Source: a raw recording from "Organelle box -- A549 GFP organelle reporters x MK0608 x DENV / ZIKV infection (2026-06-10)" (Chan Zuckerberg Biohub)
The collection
Live A549 human lung adenocarcinoma cells, each well with one GFP organelle marker and one mCherry virus reporter, are filmed with or without dengue or Zika virus, and with MK-0608 (blocks viral genome replication) or its solvent DMSO. With this marker the arms are uninfected or dengue-infected, each with DMSO or drug.

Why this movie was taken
It is one of 9 fields of the uninfected, 30 µM MK-0608 control. Top left: GFP-TOMM20, mitochondrial outer membrane (maximum projection, perhaps not the full cell depth). Top right: label-free phase, one plane. Bottom left: mCherry pAL40, a dengue infection sensor; from general knowledge, such sensors sit on the endoplasmic reticulum and move into the nucleus when cut by viral protease. Bottom right: merge, GFP green, mCherry magenta. Spinning-disk confocal, 0.352 µm per pixel; 4 frames at 0, 6, 12 and 18 h after the first frame. Cells can move, divide or detach unseen between frames. Contrast is fixed, gamma 0.7; the brightest parts can saturate. Bleaching, drift and focus are uncorrected. Fields of one well may overlap.

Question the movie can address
In uninfected cells given the drug, what do the mitochondria, the cells and the sensor look like over 18 h, and does anything change?

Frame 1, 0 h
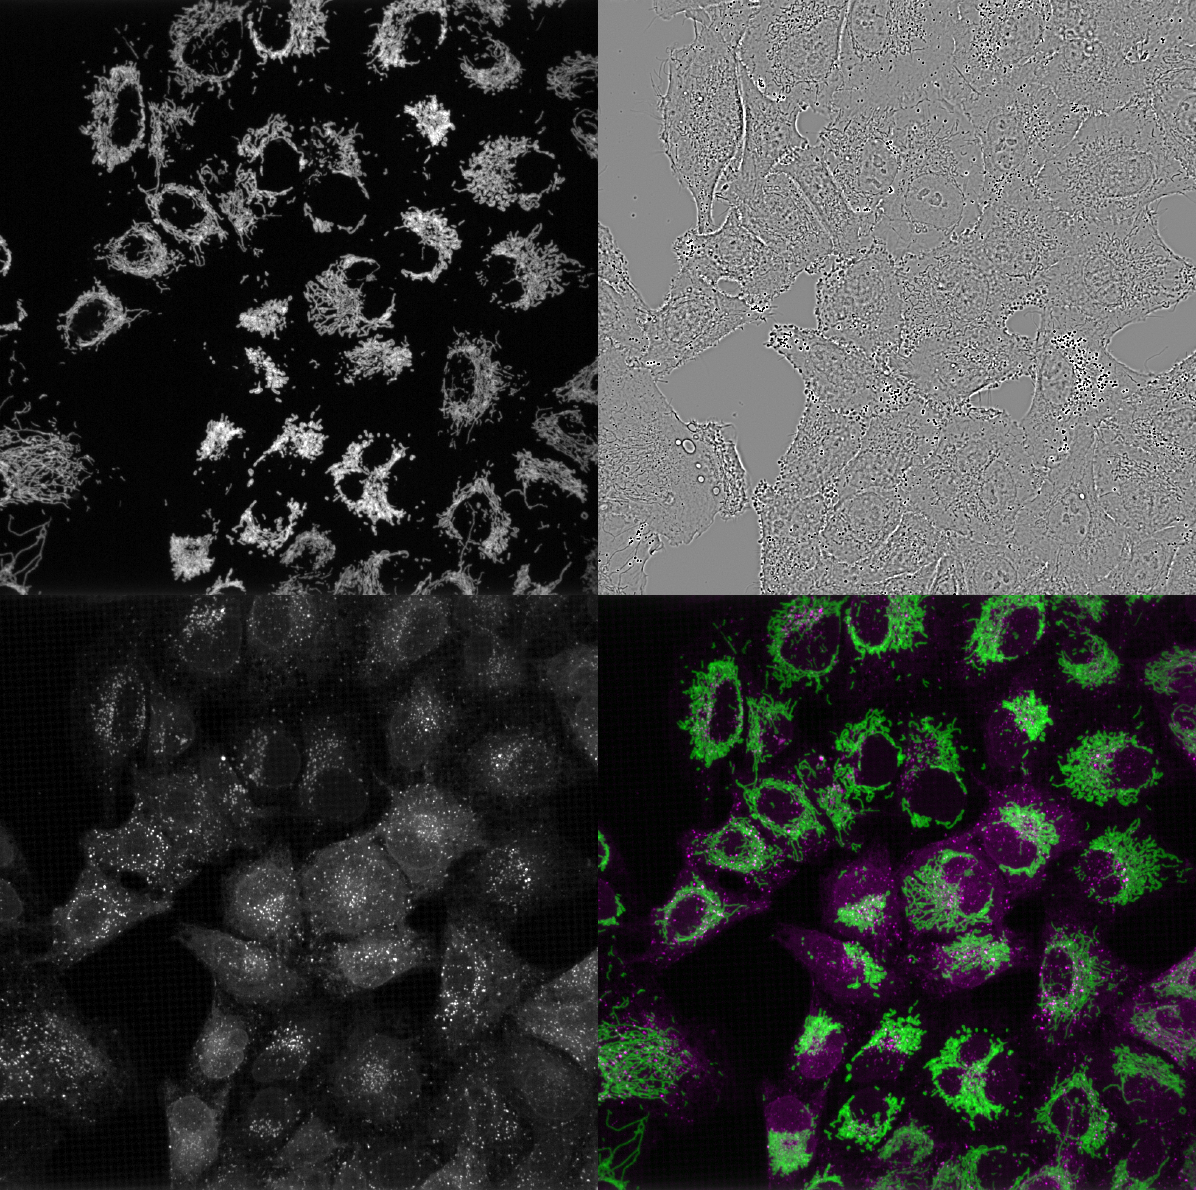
These A549 cells form a nearly continuous epithelial sheet broken by a few cell-free gaps, and with no virus present they provide the baseline for the drug alone. MK-0608 is a nucleoside analogue that, once phosphorylated by the cell, stops viral RNA polymerase. Some related 2'-C-methyl nucleosides also inhibit mitochondrial RNA polymerase in other work, so mitochondrial shape is a sensible place to look for side effects, though a change would need the DMSO arm to be blamed on the drug.

GFP-TOMM20 outlines mitochondria that normally keep fusing, dividing and travelling along microtubules. Most cells gather them around or to one side of the nucleus, with few at the periphery. Their form varies: some cells hold long, threadlike networks, notably the large spread cell beside the gap, while several central and lower cells hold compact clusters of short rods. This diversity could reflect cell-cycle stage, crowding or cell thickness.

The pAL40 sensor shows faint, uneven cytoplasmic signal plus bright puncta, often near the nucleus, probably lysosomes or aggregates holding acid-resistant mCherry. A few cells also show signal over the nucleus; without viral protease, this is background that any infection readout must exceed. The cells are spread, with nucleoli visible in many nuclei and no widespread rounding or blebbing.

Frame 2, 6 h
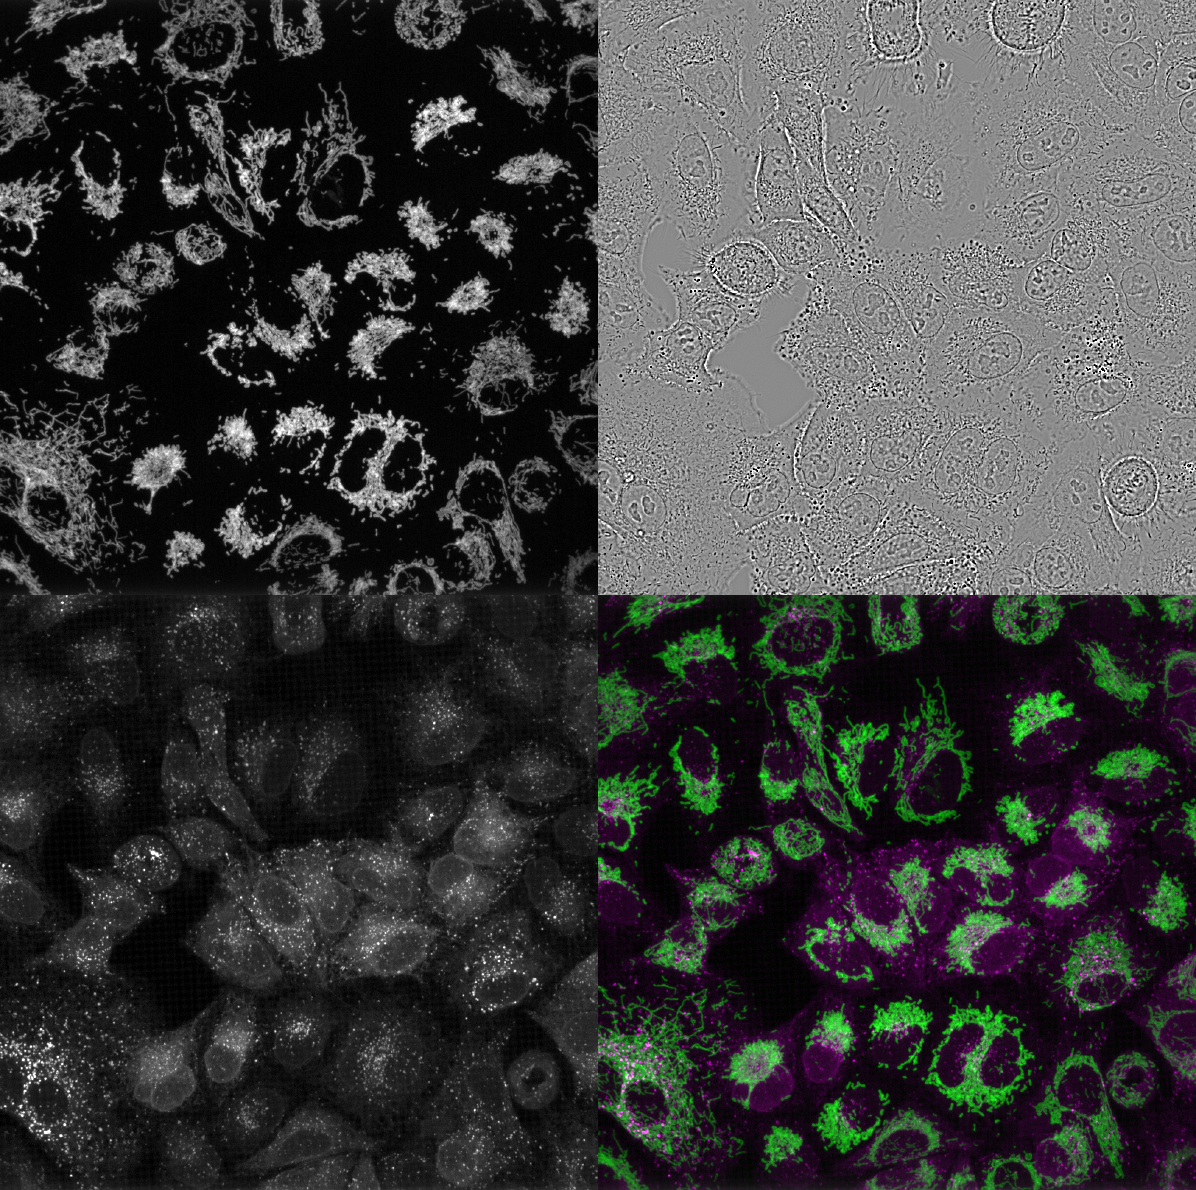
The sheet stays motile and is closing its gaps: cell-free area falls from about 12% to about 2% of the field. Cells have filled almost all of the largest space, and the gap next to the big spread cell has halved as that cell reaches further into the field, with long mitochondria extending into its periphery. Those threads probably follow microtubules, so this cell still keeps a connected, well-distributed network under the drug.

Several cells have rounded, two at the top edge, one beside the gap and one at lower right, held by fine retraction fibres. At least two are very probably in mitosis: one shows a band across its middle in phase that looks like a metaphase plate, the other a central cluster of chromosome-like strands, and in both the sensor is excluded from that place. Mitosis normally drives mitochondrial fission [PMC8595210], and here short tubules and rods lie around the cleared centre. The cells are therefore still entering division under the drug; the other rounded cells are less certain. The lower central cell holds two nuclei, each with its own outline and nucleoli in phase, and mitochondria around and between them, so it is probably binucleate.

Elsewhere, threads and dense perinuclear clusters coexist as before, giving no sign of uniform mitochondrial damage. The sensor remains mostly cytoplasmic and punctate, with nuclear rims in some cells that fit its expected ER location. The spread cell shows more bright puncta, at least partly because its nucleus and the surrounding cytoplasm have only now come into view.

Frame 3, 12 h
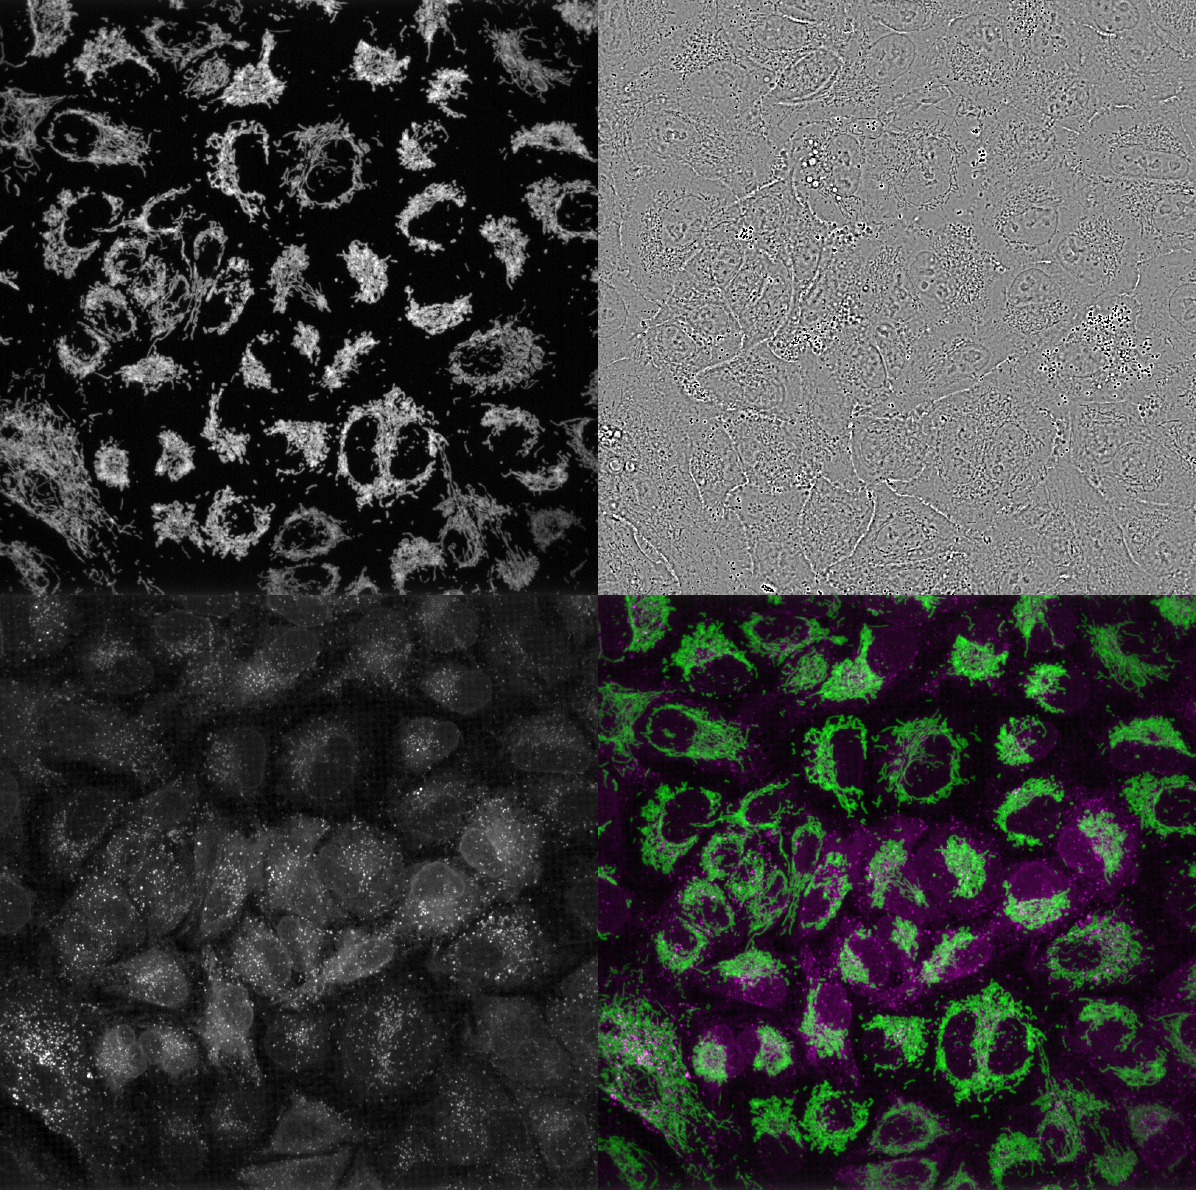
The epithelium has sealed its gaps: cells now occupy the former spaces and meet along thin, continuous borders, so motility and spreading persist under the drug. The crowded group beside the old gap now holds flattened, partly overlapping cells with mitochondria wrapped around their nuclei, and none of the earlier conspicuously rounded cells remains round. Respreading after mitosis would fit, although six-hour gaps hide divisions and detachment.

The binucleate-looking cell keeps its mitochondria around and between two nuclei, making a brief late-mitotic state unlikely. In the large spread cell, long mitochondria are now more aligned along the cell axis and less splayed, probably following microtubules as neighbours crowd it. Threads and compact clusters still coexist elsewhere, without general fragmentation.

One cell near the upper centre now holds about ten conspicuous round bodies, up to about 2 µm wide, beside its nucleus; a few smaller ones were there at 6 h. In phase they are bright where nucleoli are dark, which favours fluid-filled vacuoles such as swollen endolysosomes over dense lipid droplets, though focus can reverse this contrast. Other cells show dense groups of dark granules, as they did at 0 h. The sensor stays cytoplasmic and punctate, with faint nuclear signal in some cells and no general shift into nuclei.

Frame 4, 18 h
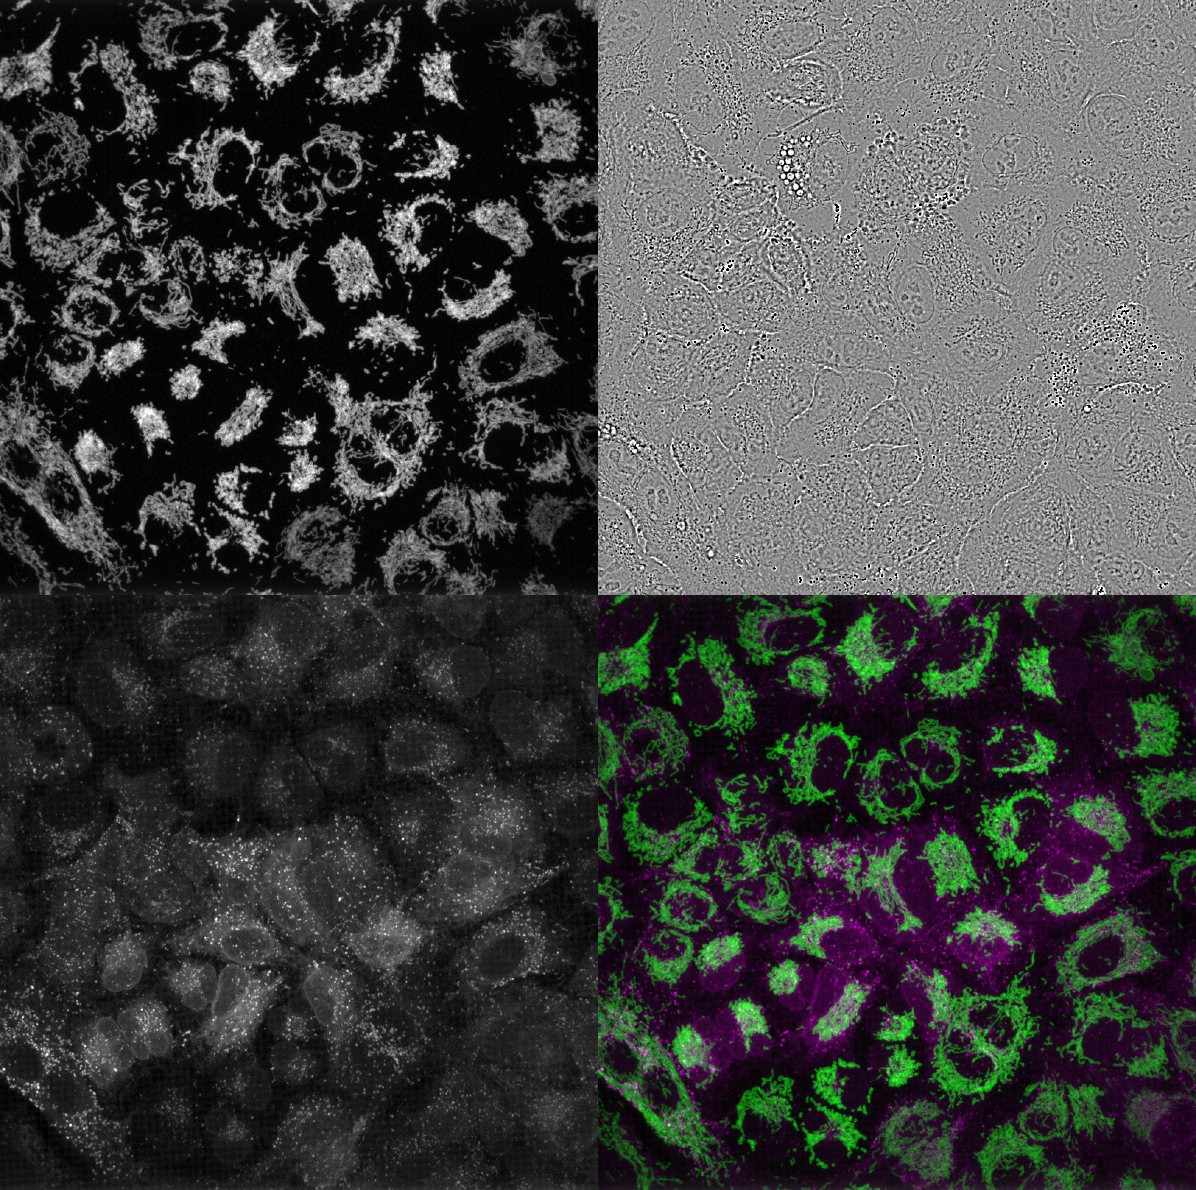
The sheet stays confluent and keeps rearranging, and cells are still dividing. Near the left side one cell has lost its nuclear outline: the sensor is excluded from an irregular central area where phase shows chromosome-like strands, and short mitochondrial tubules spread around it, so it is probably in mitosis, with little of the rounding seen at 6 h. Where one cell had a single ring of mitochondria near the upper centre, two adjoining rings now surround separate nuclei, and a dark line in the sensor signal separates them, as expected for two daughters after cytokinesis. Beside the binucleate-looking cell one compact cluster has become two, in small neighbours that share a straight border. Division fits both pairs, although cell exchange could have gone unseen. The binucleate-looking cell still encloses both spaces, now turned relative to each other.

The large spread cell has packed its long mitochondria into tighter parallel bundles, probably as neighbours confine it. One cell in the crowded group holds mostly short, dot-like mitochondria near bright sensor puncta, possibly local stress; networks elsewhere remain mixed.

The vacuolated cell near the upper centre now holds about twice as many round bodies, still no more than about 2 µm wide, so they accumulate rather than swell. The granules around the new pair beside it are dark in phase and lie at the cell margins, so they are probably a different structure. The sensor remains largely cytoplasmic and punctate, with several nuclei darker than their cytoplasm. Over 18 h, then, these cells show no widespread death, mitochondrial collapse or sensor activation; subtler drug effects need the DMSO comparison.

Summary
A549 cells form a motile epithelial sheet, whose gaps shrink from about 12% of the field (0 h) to about 2% (6 h) and are closed by 12 h, so migration and spreading continue under MK-0608. At 6 h several cells are rounded and held by retraction fibres; two show chromosome-like plates or strands from which the sensor is excluded, and another cell shows such an area at 18 h with little rounding, so cells are very probably still dividing. Two adjoining mitochondrial rings where one lay before, separated by a border at 18 h, fit a completed division, although no chromosome separation was seen.

Mitochondria normally balance fusion, fission and microtubule transport. Here, threadlike networks and compact perinuclear clusters coexist throughout. The large spread cell extends its mitochondria outward at 6 h, then aligns and bundles them at 12–18 h, probably as neighbours confine it. One crowded cell holds mostly short mitochondria at 18 h.

Without viral protease, the pAL40 sensor stays mainly cytoplasmic and punctate, with faint signal over some nuclei. One cell accumulates phase-bright vacuoles from 6 to 18 h.

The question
The movie answers it partly. It clearly describes treated, uninfected cells: all four frames show mixed mitochondrial networks and a mainly cytoplasmic sensor, without widespread fragmentation, death or nuclear accumulation. In a dengue-infected DMSO field of the same experiment, by contrast, many nuclei fill with sensor by 6 h. The main changes are gap closure (0–12 h), mitosis (6 and 18 h), mitochondrial rearrangement in individual cells and vacuole accumulation in one cell.

This movie alone cannot say whether the drug causes any of these. In two uninfected DMSO fields, rounded cells and mixed threads and compact clusters also occur, and the field that begins with gaps closes them by 18 h and contains a two-nucleus cell, so none of these needs the drug; small shifts in frequency were not tested. The movie also lacks a pre-drug frame, and TOMM20 reports outer-membrane shape, not respiration or mitochondrial transcription, which related 2'-C-methyl nucleotides can inhibit [PMC3499576]. Six-hour gaps hide divisions, deaths and cell exchange. One field cannot represent the well, and sensor brightness is confounded by possible bleaching and focus changes.

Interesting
1. A binucleate-looking cell keeps mitochondria around and between two nuclei from 0 to 18 h, and both nuclei have distinct outlines at 6 h, suggesting stable binucleation after failed cytokinesis or fusion. Confidence is fairly high for two nuclei and low for the origin. A DMSO field also holds such a cell, so the drug need not be the cause. DNA and membrane dyes with z-stacks would test it, and frequent imaging would reveal its origin.

2. Several small cells with stronger diffuse sensor signal hold compact mitochondrial clusters, notably in the lower centre from 0 to 18 h, and some have lobed or multi-part nuclei outlined by the sensor. Sensor expression could burden the ER or mitochondria, or these features could reflect cell thickness or clonal origin. Confidence is low, and brighter, more spread cells are exceptions. Per-cell volumetric measurements and sensor-free cells would test it.

3. Bright round vacuoles beside one nucleus near the upper centre are few and small at 6 h, about ten at 12 h and about twice as many at 18 h, without exceeding about 2 µm. They could be swollen endolysosomes or, less likely from their phase contrast, lipid droplets. Accumulation is fairly clear; identity and drug dependence are uncertain, and only one cell is involved. LysoTracker, a neutral-lipid dye and blinded counts against DMSO would distinguish these.

